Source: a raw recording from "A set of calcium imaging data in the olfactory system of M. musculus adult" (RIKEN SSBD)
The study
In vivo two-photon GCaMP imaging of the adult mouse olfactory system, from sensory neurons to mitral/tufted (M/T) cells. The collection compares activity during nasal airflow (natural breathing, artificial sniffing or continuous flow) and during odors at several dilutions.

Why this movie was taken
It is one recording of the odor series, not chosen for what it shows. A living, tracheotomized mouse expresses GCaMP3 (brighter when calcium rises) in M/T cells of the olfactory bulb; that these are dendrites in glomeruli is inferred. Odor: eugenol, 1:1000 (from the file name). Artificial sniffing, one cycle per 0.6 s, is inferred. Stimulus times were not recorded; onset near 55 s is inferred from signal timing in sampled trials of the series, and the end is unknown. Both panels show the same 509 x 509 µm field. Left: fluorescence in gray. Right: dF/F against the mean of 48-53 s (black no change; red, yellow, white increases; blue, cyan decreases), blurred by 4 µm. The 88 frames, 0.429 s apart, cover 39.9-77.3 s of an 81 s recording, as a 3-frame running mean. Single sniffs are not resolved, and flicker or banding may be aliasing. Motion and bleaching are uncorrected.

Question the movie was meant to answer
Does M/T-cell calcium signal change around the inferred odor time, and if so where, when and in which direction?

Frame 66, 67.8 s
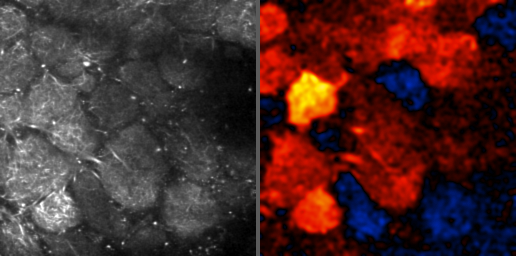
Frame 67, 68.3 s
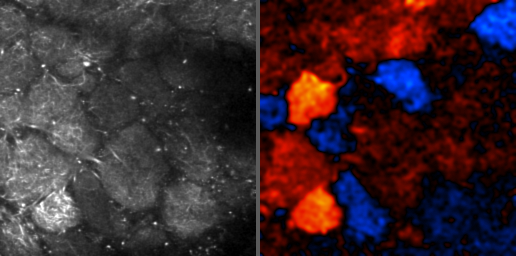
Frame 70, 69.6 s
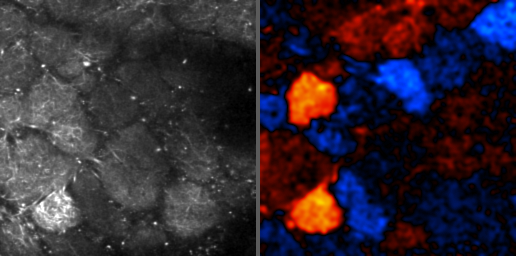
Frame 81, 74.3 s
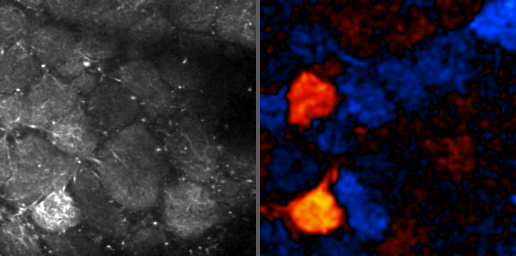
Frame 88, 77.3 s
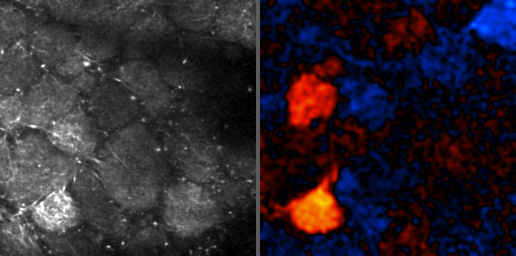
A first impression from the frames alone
M/T calcium climbs and then holds in one glomerulus just as most of the field loses its drive. In the frames, this glomerulus nearly holds through the general drop at 67.4-68.3 s. It then rises from about 37% to about 54% by 69.6 s and stays near 50-60% to the end, while neighbours on shared borders sit at or below reference. GCaMP3 decay cannot make a signal rise, so drive or gain must increase at about the time odor input seems to end. The notes report the same sequence in a second trial. Inferred candidates are a true off-response, release from lateral or presynaptic inhibition, or a high-affinity receptor that was partly blocked or saturated at full concentration and recovers as eugenol falls. The last would be a sensory rather than a circuit explanation.

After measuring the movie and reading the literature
One glomerulus brightens again as the odor leaves
In a mouse smelling eugenol, one small processing unit of the olfactory bulb dips and then brightens again at about the time the smell seems to stop and most of its neighbours go quiet, in both available recordings; why it does so is untested.

What cannot be tested comes first: there is no odor trace, other dilution, sensory-terminal imaging or pharmacology, so the cause of this event is open. The event itself is well supported.

In the densely branched glomerulus at lower left (A), calcium peaks near +95%, sags to 54%, dips to 42% at 67.8 s as the field loses its drive, then rises to 68% at 70.0 s and ends near 55%. The second trial gives 77, 53, 72 and 61%. A is 1 of 12 odor-excited glomeruli measured; 10 fall to +6% or lower in both trials, and B stays raised while declining. A search of the usable field finds no other excited tissue that rebounds in both trials. No pre-odor or odor-period window in A gives a comparable rise.

Drift, loss of pattern, clipping and display scale do not explain it. Neighbour light probably contributes to the dip, but subtracting it makes the rise larger. The movie is one focal plane; its three-frame averaging blurs timing but cannot make a sustained rise.

The first reading needs trimming. A ends above its pre-drop level in only 1 of 2 trials, and in the second trial it fades to 48% by the last sampled frame. Four regions with weak or no odor response also gain at that moment in both trials. The fiber tail above A barely shows the rise.

Slow indicator decay cannot raise a signal, so drive or gain increased. The aliased sniff ripple persists in A, and in B it is about five times its pre-odor size; C, D, K and M lose theirs. Input linked to sniffing thus continues, although sniff-linked movement cannot be excluded as the source of A's own ripple. It does not show that the odor lingers: A's ripple relative to brightness is unchanged, and E, F and G keep theirs with no raised mean. Nor does early recruitment predict the rebound, since only 1 of 4 early responders shows it.

I still favor, at about 40%, eugenol that lingers and falls while limits at full concentration lift, because nearly half of M/T glomeruli in PMC11908152, the nearest paper I opened, give less output at high than at intermediate concentration. Release of airflow-driven input from inhibition (30%) and a receptor-cell effect (15%) stay open. New relative to that paper is a rise within a single trial at the apparent offset. Juxtaglomerular OFF responses are known (PMC3578271). The probable source paper was not readable, and its supplementary traces may include this glomerulus. Two trials in one animal make this a sound observation without a demonstrated mechanism.

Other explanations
1. Release from inhibition acting on airflow-driven input, no residual odor: about 30%. For: A is sniff-linked before odor and its ripple scales with brightness, as a gain change predicts; neighbours lose drive at that moment; four weakly or un-excited regions gain together. Against: E, F and G, with the same sort of pre-odor ripple, do not gain; 10 of 12 excited glomeruli are near or below baseline. These could be inhibited themselves.
2. Receptor-cell effect alone (saturation or block recovering as odor falls): about 15%. For: early, strong response. Against: 3 of 4 early responders do not do it. Not separable without OSN imaging.
3. The stimulus steps in dilution, flow or valve state rather than ending: about 7%. For: no log. Against: 10 of 12 excited glomeruli switch to near or below baseline in both trials.
4. True off-response or self-sustained discharge: about 5%. Against: ripple persists in A, though a multiplicative artefact of sniff-linked movement cannot be excluded for A's ripple itself.
5. Artefact of depth, clipping, neighbour light, projection or averaging: about 3%. Single focal plane, no projection. A 3-frame running mean can blur timing by about 0.4 s and spread a step over three frames; it cannot turn a decay into a rise lasting 9 s. The excerpt ends at 77.3 s, so the end of the plateau is unseen. Neighbour light probably makes part of the dip but cannot make the rise, since neighbours fall.

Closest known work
Nearest opened: PMC11908152 (passages read). Awake mouse M/T glomeruli, two-photon, five concentrations; nearly half rise then fall with concentration, most often sensitive ones, explained by intra- and interglomerular inhibition. Same: cell class, glomerular scale, a mechanism that would predict more output as odor falls. Differs: separate concentration steps, other odors; offset and rebound words gave no match. Left as new: a rise within one trial at the apparent offset, in one strongly excited glomerulus.
PMC3578271 (passages read): in vivo OFF calcium responses in juxtaglomerular cells, latency following stimulus length. Differs: other cells, short pulses.
PMC3610170 (passages read): M/T glomeruli; offset can give apparent responses through sniff bursts in awake mice. Here sniffing is inferred to be artificial.
PMC4585128 (passages read): M/T GCaMP2 glomeruli respond less for minutes after a 30 s odor. Opposite direction.
PMC8085013 (passages read): eugenol-receptor (Olfr73) OSN cilia can stay active after a 1 s pulse; no bulb data.
PMC7335155, PMC9352350, PMC8127944: passages read, no post-odor rise in them.
PMC4219419, PMC8474650, PMC6597857: opened, no match for the words searched.
Odor-afterimage work (Patterson and colleagues 2013, from memory) was searched for and not found; a lead only.

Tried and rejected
Ripple as evidence for residual odor: weakened. A's ripple per brightness is unchanged, and E, F and G keep theirs without a raised mean.
Early onset as a marker of the rebound: not supported, 1 of 4.
Sniff-phase comparison: A's post phase moves back toward pre-odor (48/103/50; 91/161/126 deg), which if anything favors the airflow rival, but B and H shift similarly between during and post, and frequency error adds phase. Dropped.
Net rise above the pre-drop level: 1 of 2 movies without neighbour subtraction.
Fiber tail above A: from trough to post only 20 -> 26 and 20 -> 21, after 48-50 before the drop, so it hardly shows the rise; contaminated by neighbours.
A in Eugenol_1 falls to 48% in the last sampled frame, so 'holds' is weaker there.
Depth, clipping and neighbour light as sources of the rise: tested, rejected.

